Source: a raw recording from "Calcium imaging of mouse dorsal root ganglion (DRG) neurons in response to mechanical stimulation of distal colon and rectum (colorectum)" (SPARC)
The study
The authors record mouse dorsal root ganglia (DRGs) kept alive ex vivo and still connected to the colorectum, to characterise how colorectal afferents respond to mechanical and chemical stimuli and in which ganglia they lie. VGLUT2-Cre mice crossed with Ai95D express the calcium sensor GCaMP6f (brighter when calcium rises) in sensory neurons.

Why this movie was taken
It is one of many recordings of different ganglia, mice and stimuli; nobody chose it for what it shows. It films the L1 DRG of a male, 20.8 weeks, zymosan group, in widefield. The file name suggests graded colorectal distension (15 to 60 mmHg), which is not certain; onset times are not recorded. Top panel: fluorescence as deposited, reduced in size. Bottom panel: the same field aligned, showing each spot's rise over its baseline relative to its surroundings (black none, white 4%), lightly smoothed in space and time. It hides field-wide changes; movement, focus shifts or debris can light it up, and rings or crescents are probably dust. 175 frames, 0 to 34.8 s, one kept in 12, so brief events can be missed. Scale not recorded. Only a small share of a ganglion's neurons serve the colon.

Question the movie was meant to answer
Do any neurons in this ganglion change their calcium signal during the recording, and if so which, when and for how long?

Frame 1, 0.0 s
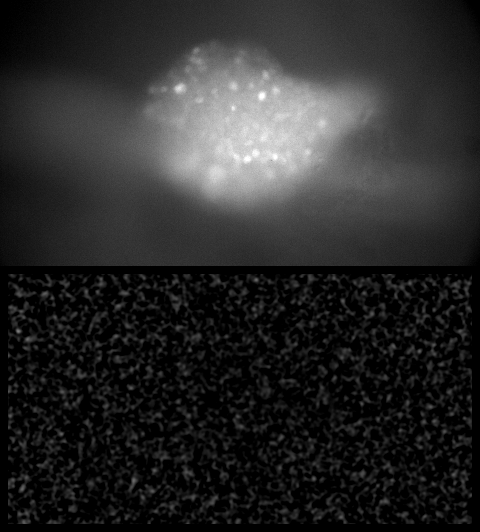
The L1 ganglion is at rest in this first frame, with no neuron showing a calcium rise above its own baseline: the change map holds only fine, noise-like mottling, and none of it matches a cell body. The ganglion is a packed cluster of sensory cell bodies, with the blurred bands on either side probably the nerve and root that carry their axons. Each neuron is pseudounipolar, sending one axon branch to the periphery and one toward the spinal cord. At L1, colonic afferents are known to arrive mainly through the lumbar splanchnic nerves.

When stretch opens mechanosensitive channels in a colonic ending, spikes travel centrally and can invade the soma, where voltage-gated calcium channels open and GCaMP6f brightens. The experiment probably probes this with graded distension. In other work, intracolonic zymosan sensitises colorectal afferents, so thresholds here might be lowered.

Some somata along the upper margin and lower middle already stand out from the diffuse glow of out-of-focus neurons. Their brightness alone does not show firing; it may reflect more GCaMP6f, a shallower position, or high resting calcium in a stressed cell. Since few L1 neurons serve the colon, I would expect any response to be sparse.

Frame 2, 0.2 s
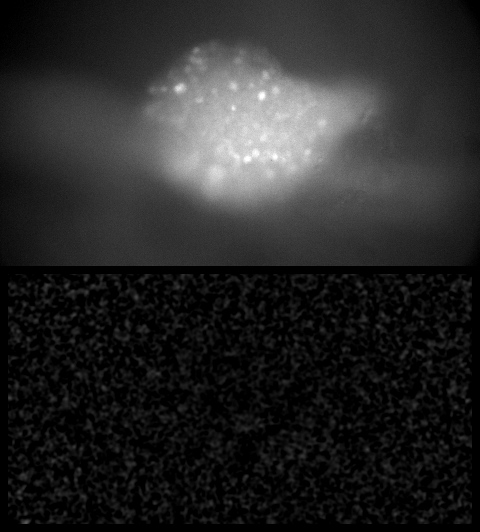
The ganglion's neurons stay at rest over this fifth of a second: no cell body raises its calcium above its own baseline, and the change map holds only mottling, which is fainter than before and spread evenly over tissue and empty background alike. The slight drop in mottling probably reflects the smoothing in time having more frames to average, not neurons falling quiet.

The bright somata along the upper margin and lower middle keep the same brightness, which fits a steady difference in GCaMP6f content, depth or resting calcium better than ongoing firing, though 0.2 s is too short to settle it. GCaMP6f typically rises within tens of milliseconds of a spike and decays over hundreds, so a burst in an in-focus neuron would probably have left a trace here; a single spike in a large soma could still be lost in the noise.

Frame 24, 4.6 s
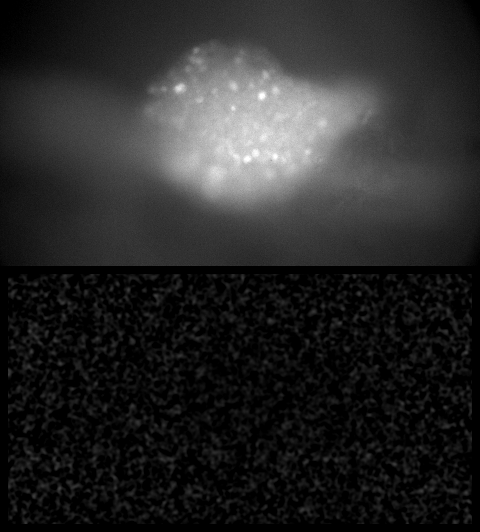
The ganglion stays quiet for these 4.4 s: no soma shows a calcium rise that persists from one sampled moment to the next, and the faint specks in the change map come and go without matching any cell body. Most DRG neurons are known to be silent without input, so either distension has not begun or any stretch is not driving enough spikes into these somata to lift GCaMP6f above the noise. If zymosan has sensitised colonic afferents here, it has not produced visible spontaneous bursts.

The bright somata along the upper margin and lower middle hold their brightness throughout. This strengthens the reading that they differ in GCaMP6f content, depth or resting calcium, because intermittent firing should make them fluctuate over seconds. Perfectly steady firing could still hide in the baseline, and a single brief transient could fall between sampled frames.

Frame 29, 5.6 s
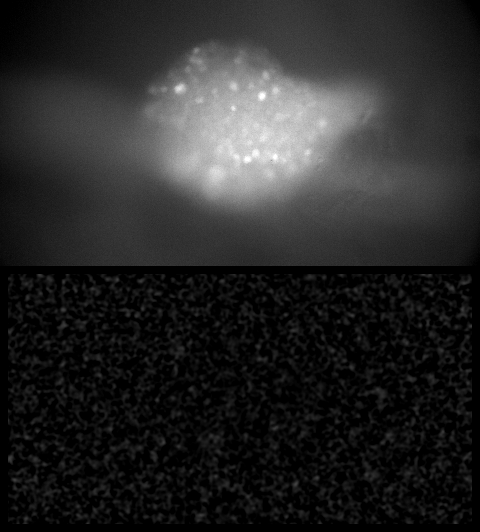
The ganglion may be starting to show activity at one small site, though it is too early to call it a neuron. Between about 5.4 and 5.6 s a tiny signal edges up beside one of the bright lower-middle somata, next to a small dark speck; a soma beginning to fire could do this, and so could noise. The bright somata along the upper margin and lower middle keep their brightness.

In the last moment, a faint patch also appears in the change map over the large, blurred somata at the lower margin. It is no stronger than specks that lie off the tissue, including one beyond the ganglion's tapered end, so I would not call it a response. An out-of-focus neuron could look this diffuse, because scattering spreads and dilutes its GCaMP6f signal, but a small focus shift could too; a genuine burst should strengthen or persist.

The quiet of the other somata still cannot separate an unstimulated colon from a stretch that recruits almost none of the neurons visible here.

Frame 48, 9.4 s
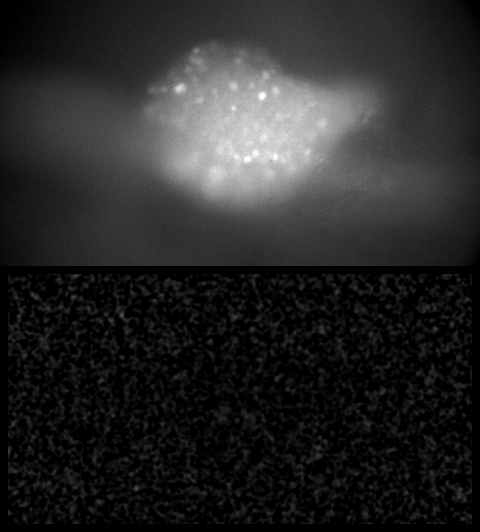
One small site beside the dark speck in the lower-middle ganglion now brightens repeatedly, and it is probably a neuron firing weakly. Its signal holds from about 5.6 to 6.6 s, returns at 7.4 to 7.8 s and 8.4 to 8.8 s, and is lost by 9.4 s; its raw fluorescence runs roughly 3% above its starting level. In other recordings of this ganglion, focused at a different depth, the same place shows a rounder, soma-like signal that also waxes and wanes, which favours a cell over tissue slipping past the speck. Short clusters of spikes would give such a course, because GCaMP6f decays within about a second.

The patch over the large, blurred somata at the lower margin did not strengthen or persist, so it was probably noise. A similarly faint, diffuse patch by the lower-middle somata at 9.4 s is no stronger than a speck outside the ganglion.

The bright somata keep their brightness through more than 9 s, which further favours stable differences in GCaMP6f content, depth or resting calcium over intermittent activity. Without an onset time, the weak firing cannot be tied to distension.

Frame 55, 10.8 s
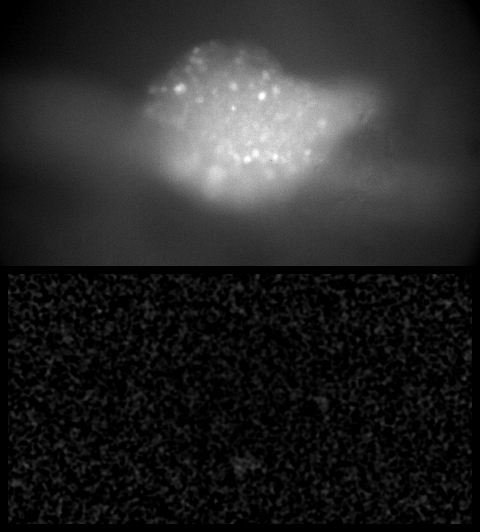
A second, out-of-focus neuron probably begins to fire at the ganglion's lower margin. Just below the large, blurred somata, a diffuse patch is barely visible from about 9.6 s, becomes clearer by 10.4 to 10.6 s and is still there at 10.8 s. Unlike the random specks, it holds its place.

Its rise is only about 1% and it lacks a cell-shaped outline, as expected if overlying tissue spreads the light of a soma lying out of the focal plane. It lies where the ganglion's glow falls off steeply, so movement was a fair suspicion. However, other recordings of this ganglion show a signal at the same place, rounder and stronger when focused at another depth and with a different time course, so a neuron is the better reading. GCaMP6f sums calcium from successive spikes, so a steady low rate could hold it up.

The small neuron beside the dark speck brightens again from 10.0 to 10.4 s and then fades. A second faint patch on the flank toward the tapered end appears only at 10.8 s and may be noise. The bright, in-focus somata remain steady.

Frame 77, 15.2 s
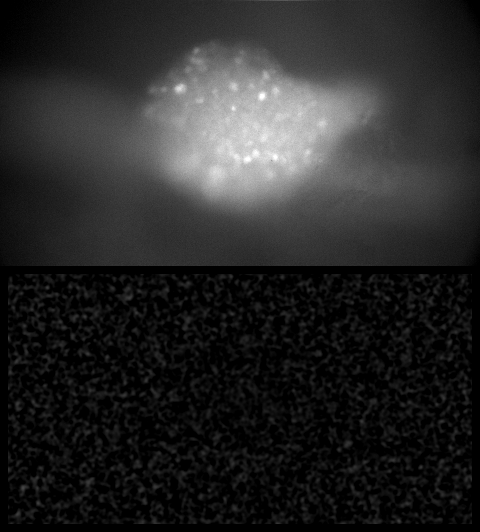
The out-of-focus neuron at the ganglion's lower margin keeps its calcium raised for about 5 s and then winds down. Its signal stays in roughly the same place, waxing and waning, is still clear at 13.8 s, weaker at 14.4 s and blends into the map's mottling by 15.2 s, although its averaged raw fluorescence is then still about 0.8% up, against 1.3% at its height.

That course fits firing at a low, uneven rate that tapers rather than stops cleanly, since GCaMP6f falls back within about a second once spikes cease. The flank patch at 10.8 s did not last, so nothing suggests that one movement lit both. Its identity as a cell still rests largely on other recordings of this ganglion, because here it never takes on a cell's outline.

The small neuron beside the dark speck is silent from about 11.4 s to the end of this stretch, so the two do not fire together. The sharply focused somata stay steady.

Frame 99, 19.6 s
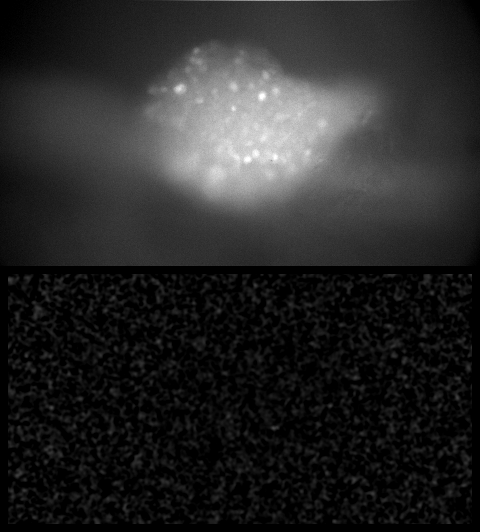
The small neuron beside the dark speck resumes firing after about 4 s of silence. It is clear at 16.0 to 16.2 s, weaker at 16.6 s, partly recovers at 17.0 s, is faintest near 17.4 and 18.6 s, peaks again at 18.0 s and is still visible at 19.6 s. Its raw fluorescence runs about 2 to 4% up throughout, so the calcium never fully clears between bursts; clustered spikes about a second or two apart would do this.

The signal is smaller than the bright soma it adjoins, and that soma itself does not brighten. The cell is therefore probably a separate neuron partly hidden by the bright soma and the speck, which would flatten its outline. Slight movement past the speck is an unlikely cause: the tissue shifts by less than a pixel, and that would mostly brighten the speck itself, not the tissue beside it.

The lower-margin neuron is near baseline, with only faint flickers, one of them at 19.6 s. The other sharply focused somata stay quiet, so no strong, sustained, distension-like discharge is visible.

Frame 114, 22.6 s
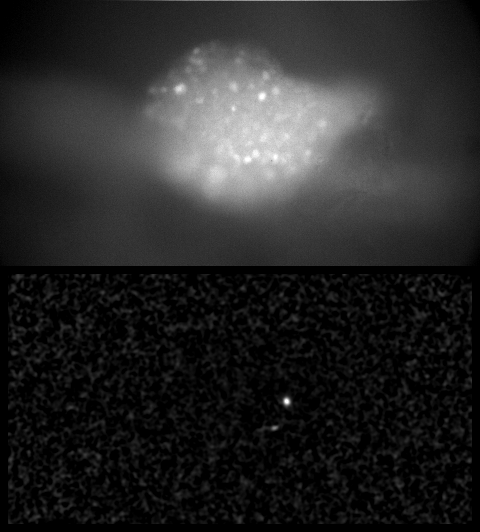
One neuron in the lower-middle ganglion now raises its calcium far more strongly than any cell so far. Its signal is faint at 21.6 s, clearer at 22.0 s and at or near the top of the map's range by 22.6 s. It is compact and round like a soma, and it lies above the small neuron beside the dark speck, in tissue where no bright cell stood out. The neuron therefore had little resting fluorescence, and its previous dimness did not mean it was unresponsive. A climb over about a second suggests a train of spikes, with calcium entering faster than it is cleared, although the temporal smoothing blurs the onset. Movement is unlikely, because the sharp-edged bright somata do not light up too.

The small neuron beside the dark speck fires its strongest burst so far, peaking near 20.6 s and again at 21.6 s, and is waning as the strong responder climbs. A faint, broad glow also appears nearby around 20 to 22 s, among the somata on the side toward the large, blurred cells; it could be another out-of-focus neuron, but it is too weak to count. Distension could recruit these cells, but without an onset time that is a guess.

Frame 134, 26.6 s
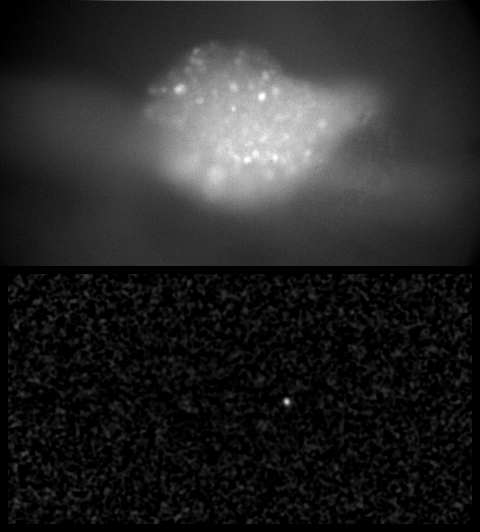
The strong responder keeps its calcium raised throughout these 4 s, so its response has now lasted about 5 s and is still going. Its signal is largest near 23.2 s, where the map is saturated and raw fluorescence is nearly 9% up, then declines to a low of about a third of that at 26.0 s and partly recovers by 26.6 s. Slow calcium clearance from the soma could account for the decline, but not for the recovery. The neuron therefore probably kept firing at a falling rate and then fired another burst. Such a course would fit an afferent adapting to a held stretch, though irregular spontaneous discharge, which inflammation can promote in other preparations, fits as well.

The small neuron beside the dark speck is silent by 24.0 s and fires a weak burst around 25.4 to 26.0 s, when the strong responder is near its weakest, so the two do not share one movement or one input rhythm. The lower-margin neuron returns faintly from about 24.0 to 24.8 s. No sharply focused bright soma joins in, as expected if few L1 neurons serve the colon, but it does not prove that any of these cells does.

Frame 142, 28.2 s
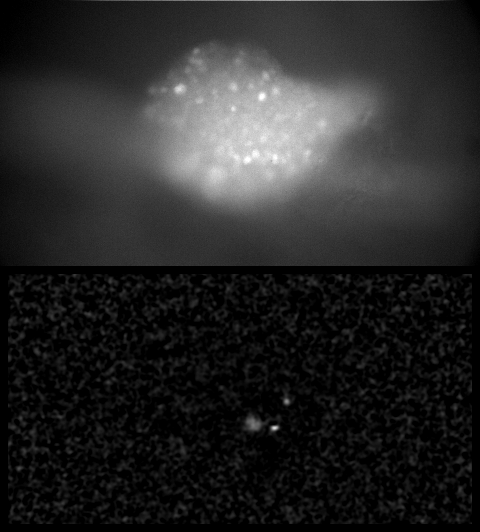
Another neuron, lying out of focus among the bright lower-middle somata, now raises its calcium while the strong responder declines. A broad, soft patch is barely visible at 27.2 to 27.6 s, then is clear at 28.0 and 28.2 s. It is wider than the sharp somata it overlaps and does not trace their edges, so scattered GCaMP6f light from a firing neuron outside the focal plane fits better than a sideways shift. Recordings of this ganglion focused at another depth show a compact, soma-sized signal at this very place, which makes a neuron the secure reading.

The small neuron beside the dark speck climbs at about the same time and gives the strongest signal by 28.0 to 28.2 s, with raw fluorescence about 7% up. The near-coincidence could mean shared input reaching both cells, or chance; the small neuron has been bursting on and off for much of the recording, whereas the out-of-focus one has not.

The strong responder dips at 27.0 to 27.2 s, partly recovers by 27.4 to 27.6 s, then weakens, still above baseline after about 6.5 s. This suggests uneven, waning firing.

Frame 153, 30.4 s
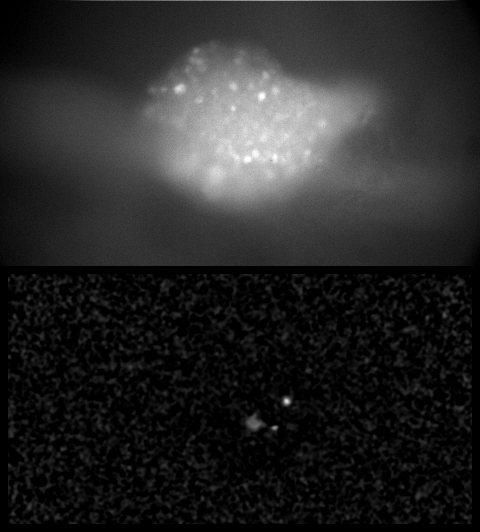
The strong responder fires a fresh burst after its weakest spell so far. Its calcium sinks to about a fifth of its first peak by 29.2 s, stays low at 29.6 s, edges up at 30.0 s and by 30.4 s has climbed to about half that peak, again as a round, soma-shaped signal. Such a fast rise needs new calcium entry, so the earlier decline was a lull rather than the end of the response. Repeated bursts fit a smoothly adapting afferent less well; phasic input, perhaps from colonic contractions or a further pressure step, or irregular spontaneous firing could produce them.

The out-of-focus neuron stays raised for over 2 s, dipping at 29.6 s and recovering by 30.2 s. The small neuron beside the dark speck holds its highest calcium of the recording so far, from 28.6 to 29.6 s, then fades smoothly over about a second, as GCaMP6f would when a burst stops; the ganglion's small sideways jump near 29.3 s does not change it, which again argues against movement. The three cells fade and recover at different moments, so they are unlikely to share one drive, and no bright soma joins in.

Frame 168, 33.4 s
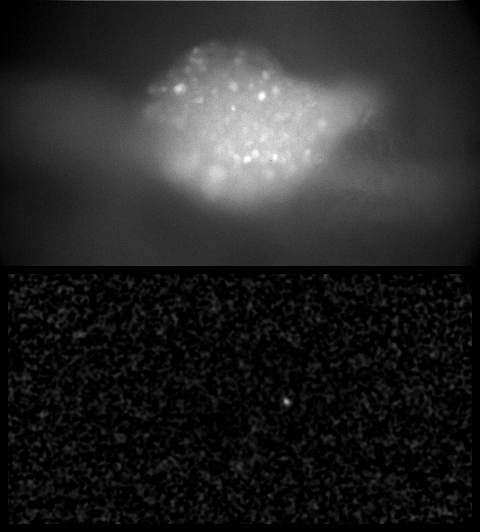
The strong responder keeps firing in bursts while the out-of-focus neuron among the lower-middle somata winds down. The strong responder's calcium stays high at 30.8 s, dips at 31.4 s, climbs again by 32.0 to 32.4 s and is falling by 33.4 s, though still well above baseline. Because each recovery needs new calcium entry, spikes probably arrive in clusters a second or two apart, and its activity, with one deep lull, now spans about 12 s.

The out-of-focus neuron is clear and more rounded at 31.4 s, weakens from 32.0 s and is lost by 33.4 s, about 5 to 6 s after it appeared. Its gradual fade over about 2 s suggests tapering firing or slow calcium clearance. The small neuron beside the dark speck has already fallen back by 31.4 s, and the strong responder bursts again as the patch fades, so the three may have different inputs or adaptation.

The lower-margin neuron flickers back faintly at 33.2 to 33.4 s. None of the sharply focused bright somata joins in.

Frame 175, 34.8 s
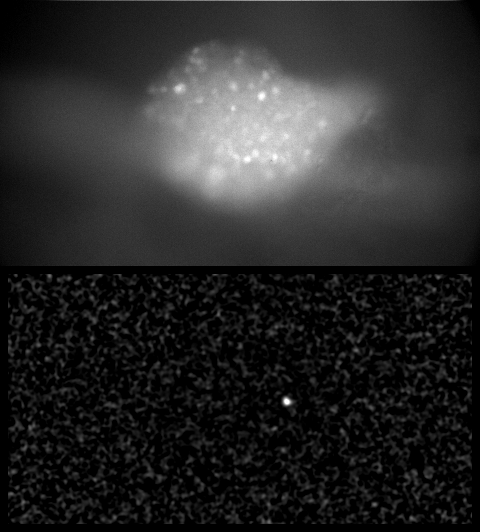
The strong responder ends the recording in another burst. Its calcium keeps falling to a low at 33.8 to 34.0 s, about a quarter of its first peak, then turns upward by 34.4 s and is at or near the top of the map's range by 34.6 to 34.8 s. Such a steep rebound needs a new volley of spikes, and it comes about 2.5 s after the last burst, supporting clustered firing. Rhythmic colonic contractions could pace it, as could intrinsic bursting in a sensitised neuron; nothing here separates them.

The small neuron beside the dark speck fires weakly again over 34.0 to 34.6 s and is easing at 34.8 s. Its burst and the strong responder's overlap this time, but earlier ones often did not, so a shared drive is unproven.

The out-of-focus neuron among the lower-middle somata stays quiet. The recording therefore stops with two cells active. The strong responder has been raised from about 21.6 s for at least 13 s, with no recovery seen. Whether any of these cells serves the colon remains unproven.

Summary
L1 sensory neurons carry signals from the periphery, including the colon, to the spinal cord. When their spikes invade the soma, calcium enters and GCaMP6f brightens. Most visible neurons held steady throughout, including the brightest somata, so high resting fluorescence did not mark active cells. Four sources changed. A small neuron beside a dark speck fired weakly on and off from about 5.4 to 10.8 s, from 15.8 to 23.5 s, around 25.6 s, strongly from 27.4 to 31 s, and again near 34.5 s. An out-of-focus neuron at the lower margin was raised from about 9.6 s to 15 s and flickered back faintly later. From about 21.6 s, one previously inconspicuous neuron gave the strongest response, peaking near 23 s at almost 9%, sinking to about a fifth of that by 29.2 s and rebounding at 30.6 s, around 32 s and at 34.8 s. Those rebounds require new calcium entry, probably from clustered spikes. An out-of-focus neuron among the lower-middle somata rose from about 27.2 s and was lost by 33.4 s. Distension could have driven the firing, and zymosan could have sensitised it, but the movie shows neither.

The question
Yes, partly answered. One neuron changes its calcium convincingly, from about 21.6 s for at least 13 s, with a deep lull around 29.2 to 29.6 s; it is still strongly raised at 34.8 s, so its full duration is unknown. The 22.6, 30.4 and 34.8 s frames show it best. A second, out-of-focus neuron is active from about 27.2 s until shortly before 33.4 s, clearest at 28.2 and 31.4 s. Two more are probable: the small neuron beside the speck, clearest at 20.6 and 28.6 s, and the lower-margin neuron, clearest from 10.6 to 13.8 s. Other recordings of this ganglion show signals at the last three places with different timing, and rounder or more compact at another focal depth, so movement is an unlikely cause. A faint glow among the lower-middle somata at 20 to 22 s stays unconfirmed, and brief or deep responses could be missed. The movie cannot say whether any of these cells serves the colon, or what stimulus, if any, drove it.

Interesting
1. The strong responder was near silent in the mucosal-flow recording at the same focus, whereas the other three places were active in both distension and flow recordings. It may be stretch-sensitive, while the others fire spontaneously or answer both stimuli, as muscular-mucosal afferents do in L6 ganglia (PMC6513768). Confidence is moderate for the difference and low for the cause, with one recording per condition at this focus. Repeated, logged pressure steps and flow, with unstimulated periods, would test it.

2. The strong responder's late rebounds come about 1.5 to 3 s apart. Colonic contractions or intrinsic bursting could pace them. The repeated rises are fairly secure; any rhythm is not, with so few uneven cycles. Full-rate imaging with simultaneous colonic pressure, then blocking contractions with nifedipine applied only to the colon, would help separate these causes.

3. The strong responder was dim at rest while bright somata stayed silent. Bright cells might have high resting calcium or damage, or simply more GCaMP6f or unstimulated targets. The contrast is clear, its cause unknown. A viability dye, ratiometric calcium imaging and a final potassium depolarisation would test health and reporter range; colonic retrograde tracing would test target.

